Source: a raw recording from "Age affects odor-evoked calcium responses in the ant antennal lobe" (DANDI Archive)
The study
The authors image odour-evoked calcium in the antennal lobe of living clonal raider ants (Ooceraea biroi) and ask whether odour coding differs between young, nurse-like ants (about two weeks old) and older, forager-like ants (about two months old). Ants received five general odorants, two alarm pheromones or paraffin oil solvent.

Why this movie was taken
It is one recording of many, not chosen for what it shows. An 18-day-old worker (clonal line B; ie1-DsRed, ObirOrco-QF2, 15xQUAS-GCaMP6s) is given 48% 4-methyl-3-heptanone, an alarm pheromone, triggered from 2.4 to 7.4 s. GCaMP6s reports calcium in Orco-positive olfactory sensory axons in the glomeruli. Two-photon, right antennal lobe; up is lateral, right is anterior, though the picture may be rotated or mirrored. Top row: mean of 4 planes 25-70 µm deep; bottom row: mean of 4 planes 85-130 µm deep, with separate contrast. Left: fluorescence. Right: dF/F against the first 3 volumes (dark grey no change, brighter a rise, darker a fall). 40 volumes, 1.21 s apart, 0 to 47.18 s; 0.385 µm per pixel. Only 8 of 33 planes are used, so some glomeruli are missed. Planes are aligned in x and y only; depth shifts can give flicker or lobe-wide mottling, and bleaching slow dimming.

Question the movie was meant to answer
Does calcium in the antennal lobe change around the odour stimulus, and if so where, when and for how long?

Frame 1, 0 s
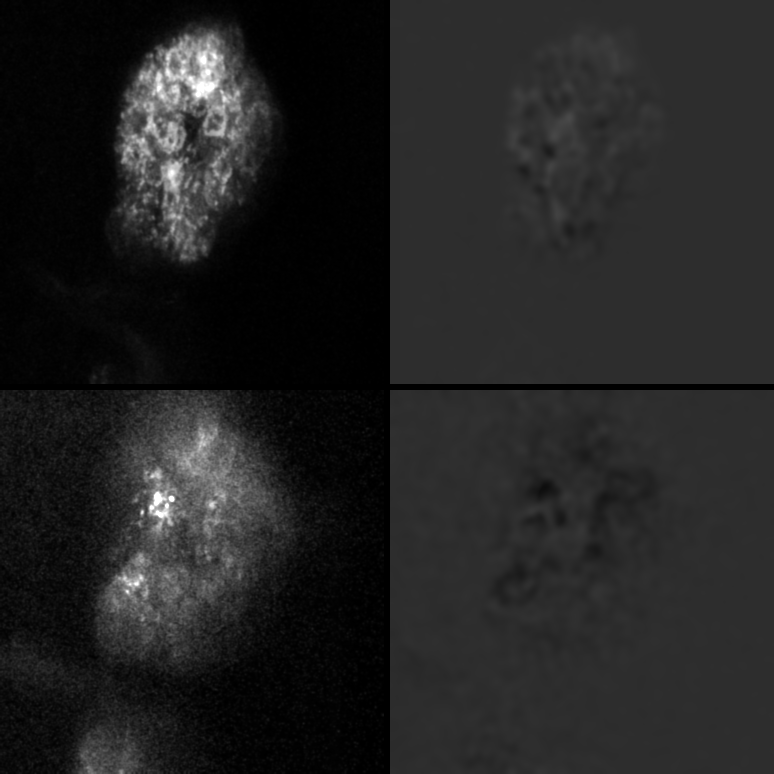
The antennal lobe is the ant's first odour relay. Olfactory sensory neurons in the antenna detect odorants through receptor complexes containing Orco, and their axons end in glomeruli, where they synapse onto projection neurons and local interneurons. In insects generally, neurons sharing a receptor converge on the same glomerulus, so an odour becomes a spatial pattern of active glomeruli; clonal raider ants have roughly 500. Only the Orco-positive axons carry GCaMP6s here, so a rise would report calcium entering sensory terminals as spikes arrive, the step that drives transmitter release, and not the output neurons' activity. The test is which terminals 4-methyl-3-heptanone recruits, and for how long.

The lobe is now at rest, before odour. In the shallow planes, axon terminals outline glomeruli as small rings around dimmer centres, consistent with sensory endings concentrated at glomerular rims. Deeper, a few clusters of terminals stand out from a hazier neuropil, probably because of denser axons, more indicator or higher resting calcium; brightness alone cannot separate these. No glomerulus shows a clear calcium rise. The faint dark patches in the deep dF/F are slight dips relative to a baseline that includes this volume, and may reflect small depth shifts or resting fluctuations.

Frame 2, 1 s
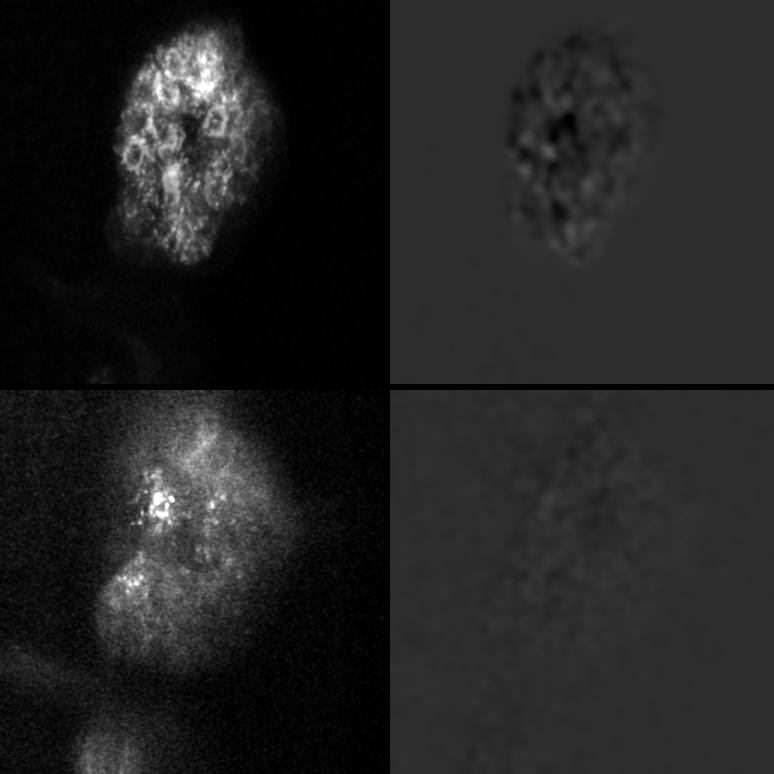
The sensory axons are still at rest, with odour more than a second away, and no glomerulus gains calcium in a way that looks like a response. In the shallow planes, small dips and rises lie side by side across the lobe, with the strongest dip in the sparsely innervated centre. At the same time the glomeruli themselves look different: one near the lobe's edge now shows a complete ring of terminals, while others near the centre have lost part of theirs. Terminals cannot rearrange in a second, so the tissue has probably shifted slightly in depth, perhaps through haemolymph pulsation or muscle movement, bringing different slices of each glomerulus into the planes.

The deep terminals have returned close to baseline, so the earlier dips there were transient, which favours movement or resting fluctuation. A real odour response should therefore exceed this mottling, stay with particular glomeruli and persist over several volumes.

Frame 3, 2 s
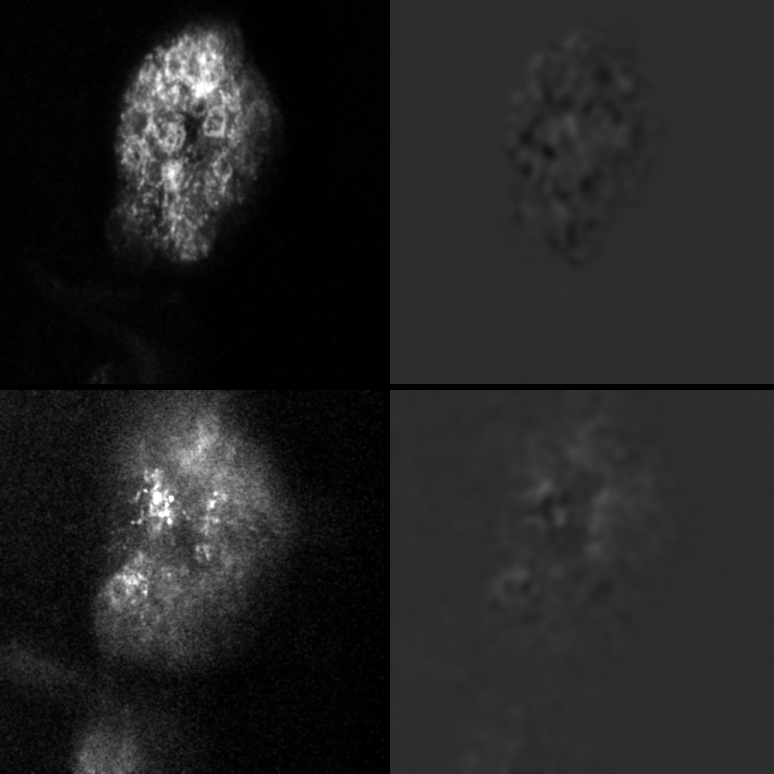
The sensory terminals are still essentially at baseline as the odour is triggered. Vapour must still reach the antenna and spikes must travel to the lobe, so little odour-driven calcium is expected yet. In the shallow lobe, the deep central dip has mostly gone, a glomerulus beside the centre has regained its ring of terminals, and the one near the edge has lost its complete outline. This reversal supports the idea that the tissue moves slightly in depth and back, rather than terminals gaining or losing calcium.

Deeper, a faint rim of increase surrounds one terminal cluster, and a string of terminals on the far side of the centre is slightly brighter, while dips sit right beside the brightest cluster. Such paired rises and dips suggest displacement, although weak spontaneous firing is possible. This volume is also part of the baseline, so any very early response would be understated; whether these deep rises grow will decide.

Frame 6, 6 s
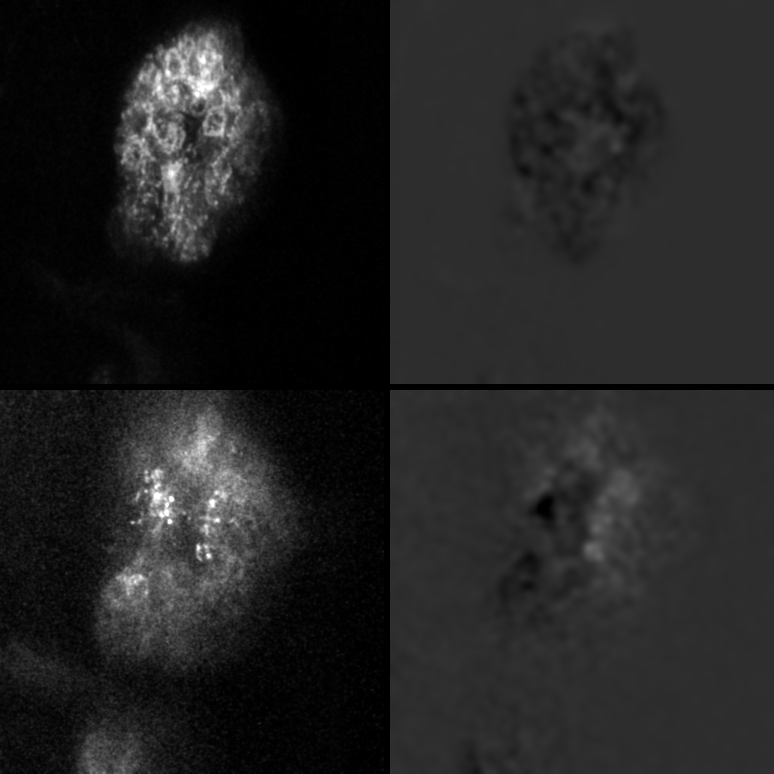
The sensory axons show no unambiguous response to the alarm pheromone yet, although the odour has been on for almost four seconds. The best candidate is in the deep lobe, where the string of terminals across the centre from the brightest cluster, with the neuropil beside it, brightens at 5 s and more by 6 s. Odour-driven spikes could be bringing calcium into these axons, but the same string was faintly raised at 2 s and mostly settled at 4 s, so the rise is not tied cleanly to odour onset.

Meanwhile the brightest cluster and the one below it dim increasingly. Inhibition of sensory terminals, known in other insects, could lower calcium, but the lower cluster also loses much of its outline while a small ring sharpens at the end of the string. A tilt or depth shift explains both better, and could hide a real response. The shallow terminals show only patchy dimming, with no glomerulus clearly activated.

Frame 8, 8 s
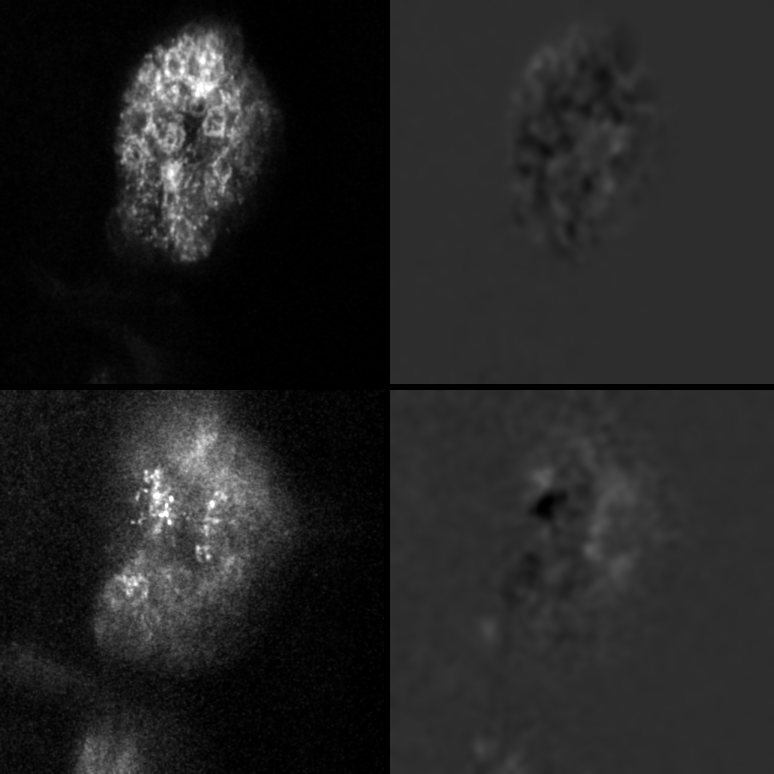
The sensory axons' first candidate response fades slightly as the stimulus ends, while a new one begins elsewhere. The deep string of terminals and its neighbouring neuropil peak at 7 s, then weaken a little by 8 s, about a second after the odour command ends. Calcium clearing from terminals could look like this, but the lower cluster regains its outline and about half of its lost signal as the small ring at the string's end fades. That opposite exchange fits the tissue partly tilting back. In a repeat trial of this ant with the same pheromone, the string did not brighten at all.

The new change is a small rise in axons at the lobe's posterior-medial margin, about 9% by 8 s, with another in a ring of terminals medial to the lobe. Odour must first reach the antenna, and in other ants given this pheromone focal responses also began about 4-6 s after the command, so these could be odour-driven calcium. One or two volumes cannot yet exclude movement.

The brightest cluster's core dims beside a rise at its lateral side, but its total signal hardly changes, which suggests displaced terminals more than inhibition. The shallow lobe gains a weak rise along its posterior-lateral edge amid shifting patches.

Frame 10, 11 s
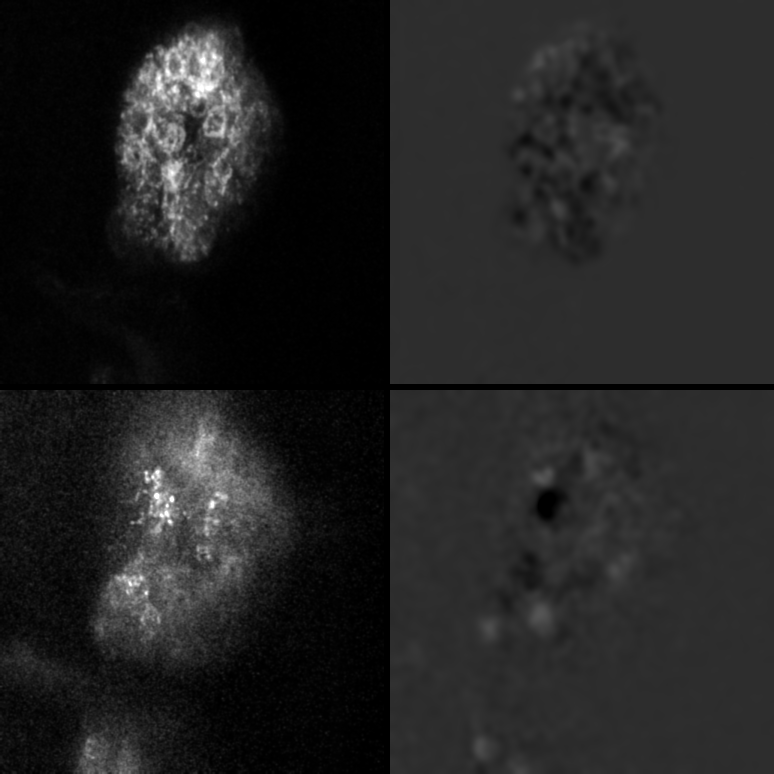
The sensory axons now show the change that behaves most like an odour response, in small glomeruli along the deep lobe's medial side. Terminals medial to the lower cluster brighten at 10 s and strengthen by 11 s, when they form a visible ring. Axons at the lobe's posterior-medial margin, already raised at 8 s, hold at about 12%, and a small ring medial to the lobe brightens with them. Calcium entry makes dim endings visible, so a ring appearing in one place need not mean that a glomerulus has moved into the sampled planes. Movement would also have to brighten three separate sites together and hold them there.

The marginal site is the most convincing, because in a repeat trial of this ant the same place rose at the same delay after the same pheromone. The glomerulus medial to the lower cluster is less certain: it did not rise in that repeat, and the lower cluster dims along its lateral edge as it brightens, so movement may contribute.

The string returns close to baseline, leaving a patch beyond its medial end. The brightest cluster keeps its dip with a rise beside it, again suggesting displacement. Shallow terminals are patchily dim, apart from a weak posterior-lateral rise.

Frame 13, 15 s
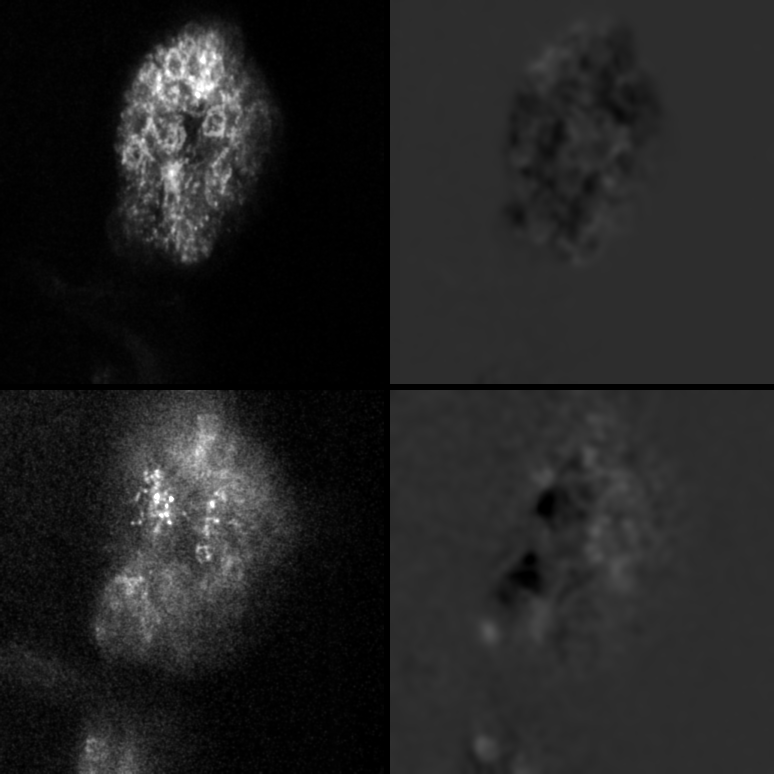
The deep lobe repeats its earlier string pattern about seven seconds after the odour command ended, which weakens the case that the 5-6 s rise was driven by the alarm pheromone. Between 13 and 15 s, the neuropil beside the string of sensory terminals brightens again, the small ring at the string's end sharpens, and the lower cluster darkens and loses much of its outline. This is the same exchange seen at 6 s. Lingering odour could reactivate axons, but calcium alone would not explain glomeruli gaining and losing outlines together, so a recurring tilt or depth shift is more likely.

The axons at the posterior-medial margin and in the ring medial to the lobe behave differently: both stay raised, at roughly 12-14%, straight through this shift. That steadiness favours a lasting calcium rise. The glomerulus medial to the lower cluster holds through 13 s, at 18%, then drops by nearly half in one volume as its ring blurs, so its signal is partly sensitive to depth. In flies, a 5 s odour can leave sensory terminals' calcium raised for tens of seconds, partly through release from internal stores (PMC3226658), so a rise outlasting the stimulus is not unusual. Shallow terminals are patchily dim.

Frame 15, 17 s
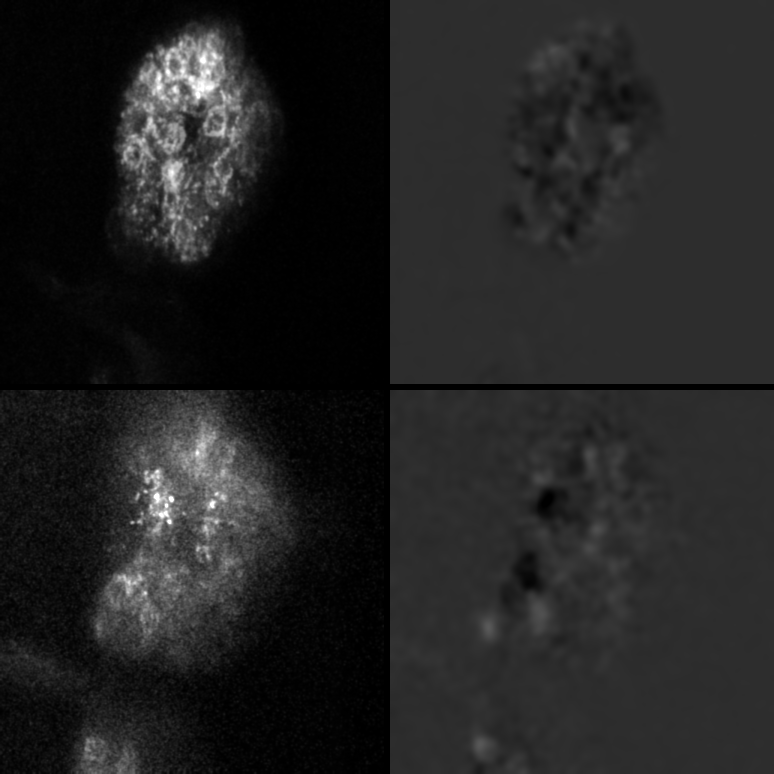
The deep sensory terminals finish a second round of the exchange seen during the odour, nearly ten seconds after the stimulus command ended, so this cycle does not track the alarm pheromone. The string of terminals and its neighbouring neuropil stay raised at 16 s, then fade by 17 s as the small ring at the string's end loses definition. The lower cluster regains part of its outline and its dip shrinks, as at 8 s. The two sides are not perfectly in step, because the lower cluster begins recovering while the string is still raised. A tilt or uneven tissue deformation could cause this lag.

The medial glomeruli do not follow that cycle. Axons at the posterior-medial margin stay about 16-17% above baseline at both volumes, the glomerulus medial to the lower cluster is back near 15%, and the ring medial to the lobe remains bright. A sustained rise at three separate sites, beginning soon after odour, fits calcium lingering in activated terminals better than the tilt that moves the string.

The brightest cluster's dip eases at 16 s and returns at 17 s. A weak rise at the shallow lobe's posterior-lateral edge peaks at 16 s, then halves; the other shallow glomeruli show only shifting patches.

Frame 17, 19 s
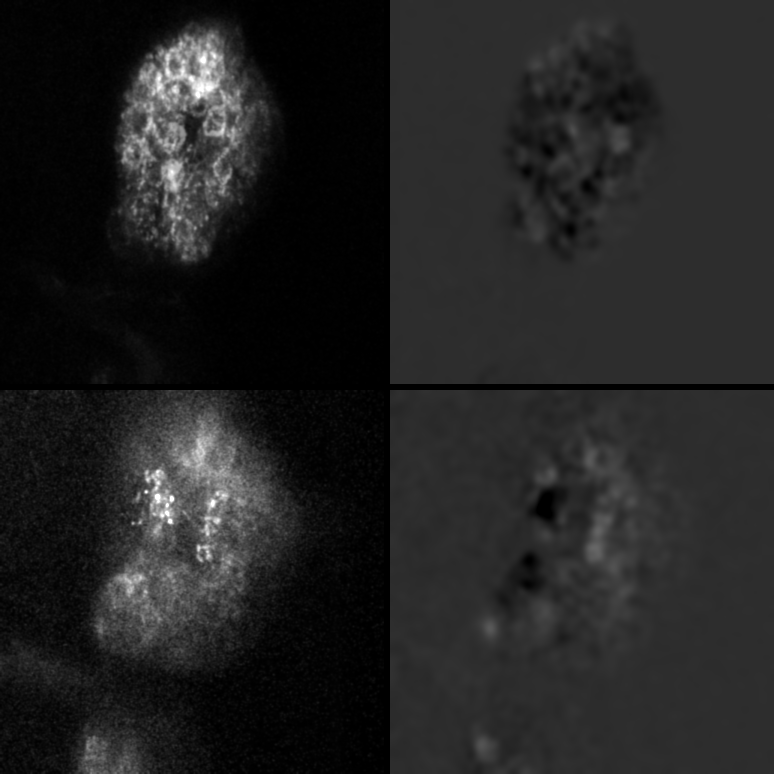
The string of deep sensory terminals brightens for a third time, nearly 12 s after the odour command ended, so these axons fluctuate without any clear tie to the alarm pheromone. The string is only weakly raised at 18 s, then stands out within one volume at 19 s as the small ring at its end sharpens again. The glomerulus medial to the lower cluster dims partly over the same step and the cluster's outline softens, which again fits different slices of glomeruli entering the sampled planes.

The axons at the posterior-medial margin stay about 14% above baseline across that step, and the ring medial to the lobe also stays raised. They are therefore largely independent of the movement and remain the best evidence for odour-driven calcium. The exchange between string and lower cluster is less complete this time: the cluster's dip breaks into smaller spots rather than spreading as it did at 6 and 15 s. Uneven tissue movement could do this, but spontaneous calcium entry into the string's axons remains possible.

The brightest cluster's dip is slightly deeper, with a small rise still on its lateral side. In the shallow lobe, a glomerulus near the edge loses its crisp ring, again suggesting movement rather than activation.

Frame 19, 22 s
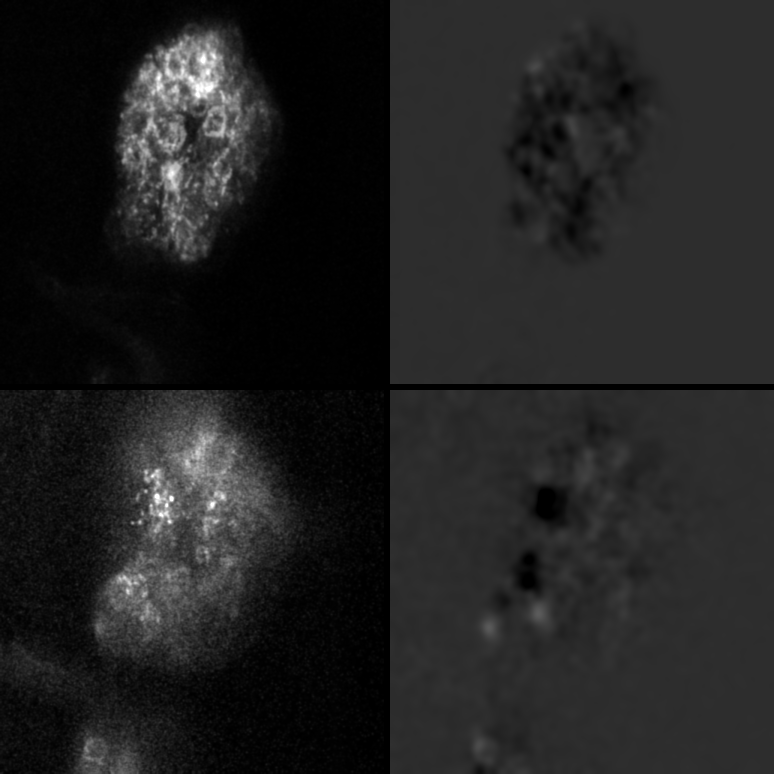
The deep string of sensory terminals completes a third rise and fall, about 14 s after the odour command ended. Its signal drops by 21 s and is nearly back to baseline by 22 s, as the small ring at its end blurs. Calcium clearing from the axons could produce this decay, but the glomerulus medial to the lower cluster brightens again over the same steps and that cluster regains its rounded outline. This opposite exchange, now seen repeatedly, fits recurring tilt or depth movement better than an alarm pheromone response in the string.

The slower rises persist beneath that movement. Axons at the posterior-medial margin remain 14-18% above baseline, the glomerulus medial to the lower cluster is at about 15%, and the ring medial to the lobe stays distinct. Such focal signals, still present 14 s after a 5 s stimulus, probably report calcium clearing slowly from terminals or continued firing to lingering odour; GCaMP6s cannot separate these.

The brightest cluster keeps a deep, slightly broader dip while the rise on its lateral side fades. That weakens the argument for simple sideways displacement; slow drift in depth is more likely, though lower resting calcium is possible. Shallow terminals remain patchily dim.

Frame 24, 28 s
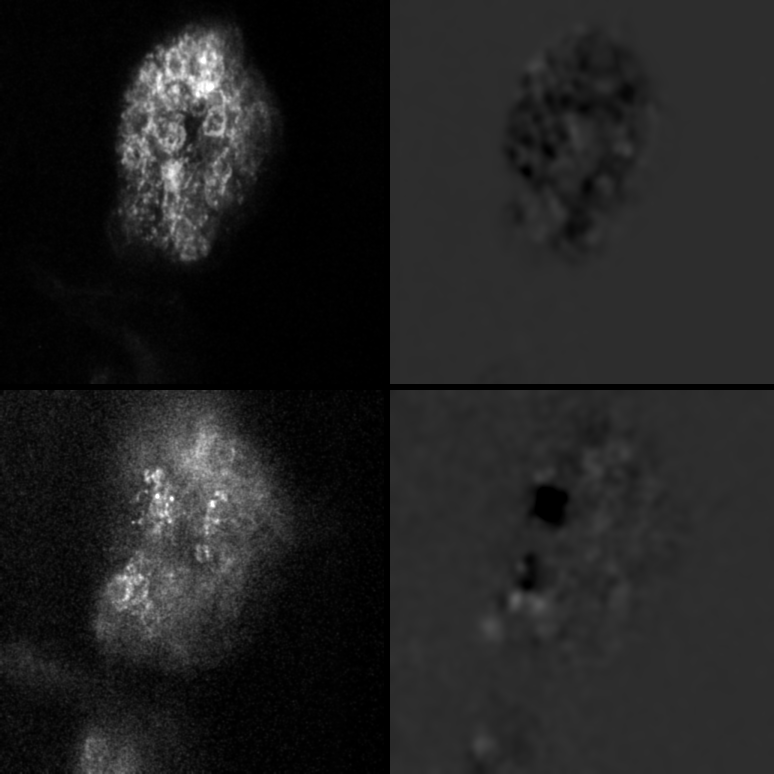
The deep sensory terminals leave their repeated exchange and settle into a slower change, about 20 s after the odour command ended. The axons at the posterior-medial margin begin to lose calcium signal, from about 14% at 23 s to 10% by 28 s. The glomerulus medial to the lower cluster stays near 10% and the ring medial to the lobe weakens gradually. Their shared, slow decline fits terminals recovering after an odour response, with bleaching and drift perhaps adding to it.

The string stays close to baseline, while the lower cluster gains a separate focal rise at its medial edge from 24 s that holds through 28 s. The cluster's ring-like outlines sharpen as its remaining dip breaks up, so this later rise more likely reflects slow depth drift than delayed activation.

The small ring at the string's end is clear again at 24 and 28 s, yet the string does not brighten and the lower cluster keeps its structure. My earlier account of one recurring tilt linking all three was too simple: the tissue probably deforms unevenly, and independent calcium fluctuations in the string remain possible. The brightest cluster dims a little further and does not recover, unlike a brief inhibition. Shallow glomeruli stay patchily dim.

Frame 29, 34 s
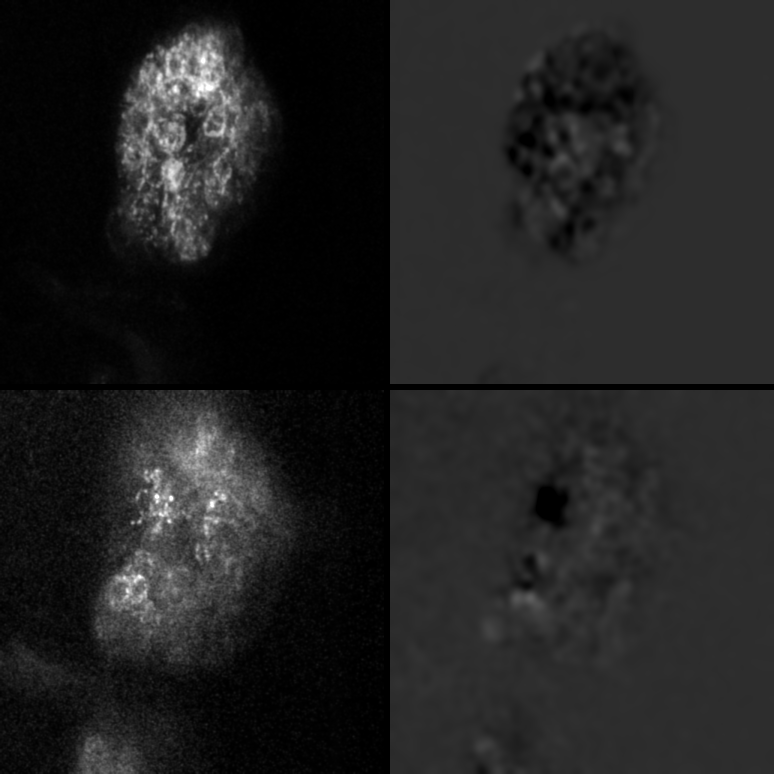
The deep sensory axons show no new sustained calcium signal more than 20 s after the odour command ended, and the earlier medial rises continue to decline. Axons at the posterior-medial margin fall slightly to about 8%, and the ring medial to the lobe fades to a similar level, while the glomerulus medial to the lower cluster stays near 10%. Slow calcium clearance fits these small residual signals.

The string brightens faintly as a thin line at 30 s, with the small ring at its end sharp, and halves a volume later. The lower cluster's dip shrinks from 29 to 30 s instead of spreading as at 6 and 15 s, so the string need not move in exchange with that cluster. A brief spontaneous calcium rise is possible, but so is local movement, because the ring blurs again by 34 s.

The lower cluster keeps the newer rise at its medial edge, which began too late to be a simple response to a 5 s pulse and fits slow drift. The brightest cluster remains dim. Shallow terminals dim by only another percent or two at 33-34 s, but their pattern of bright and dim spots shifts abruptly. Bleaching would be more gradual and leave the pattern intact, so a depth shift is more likely than inhibition.

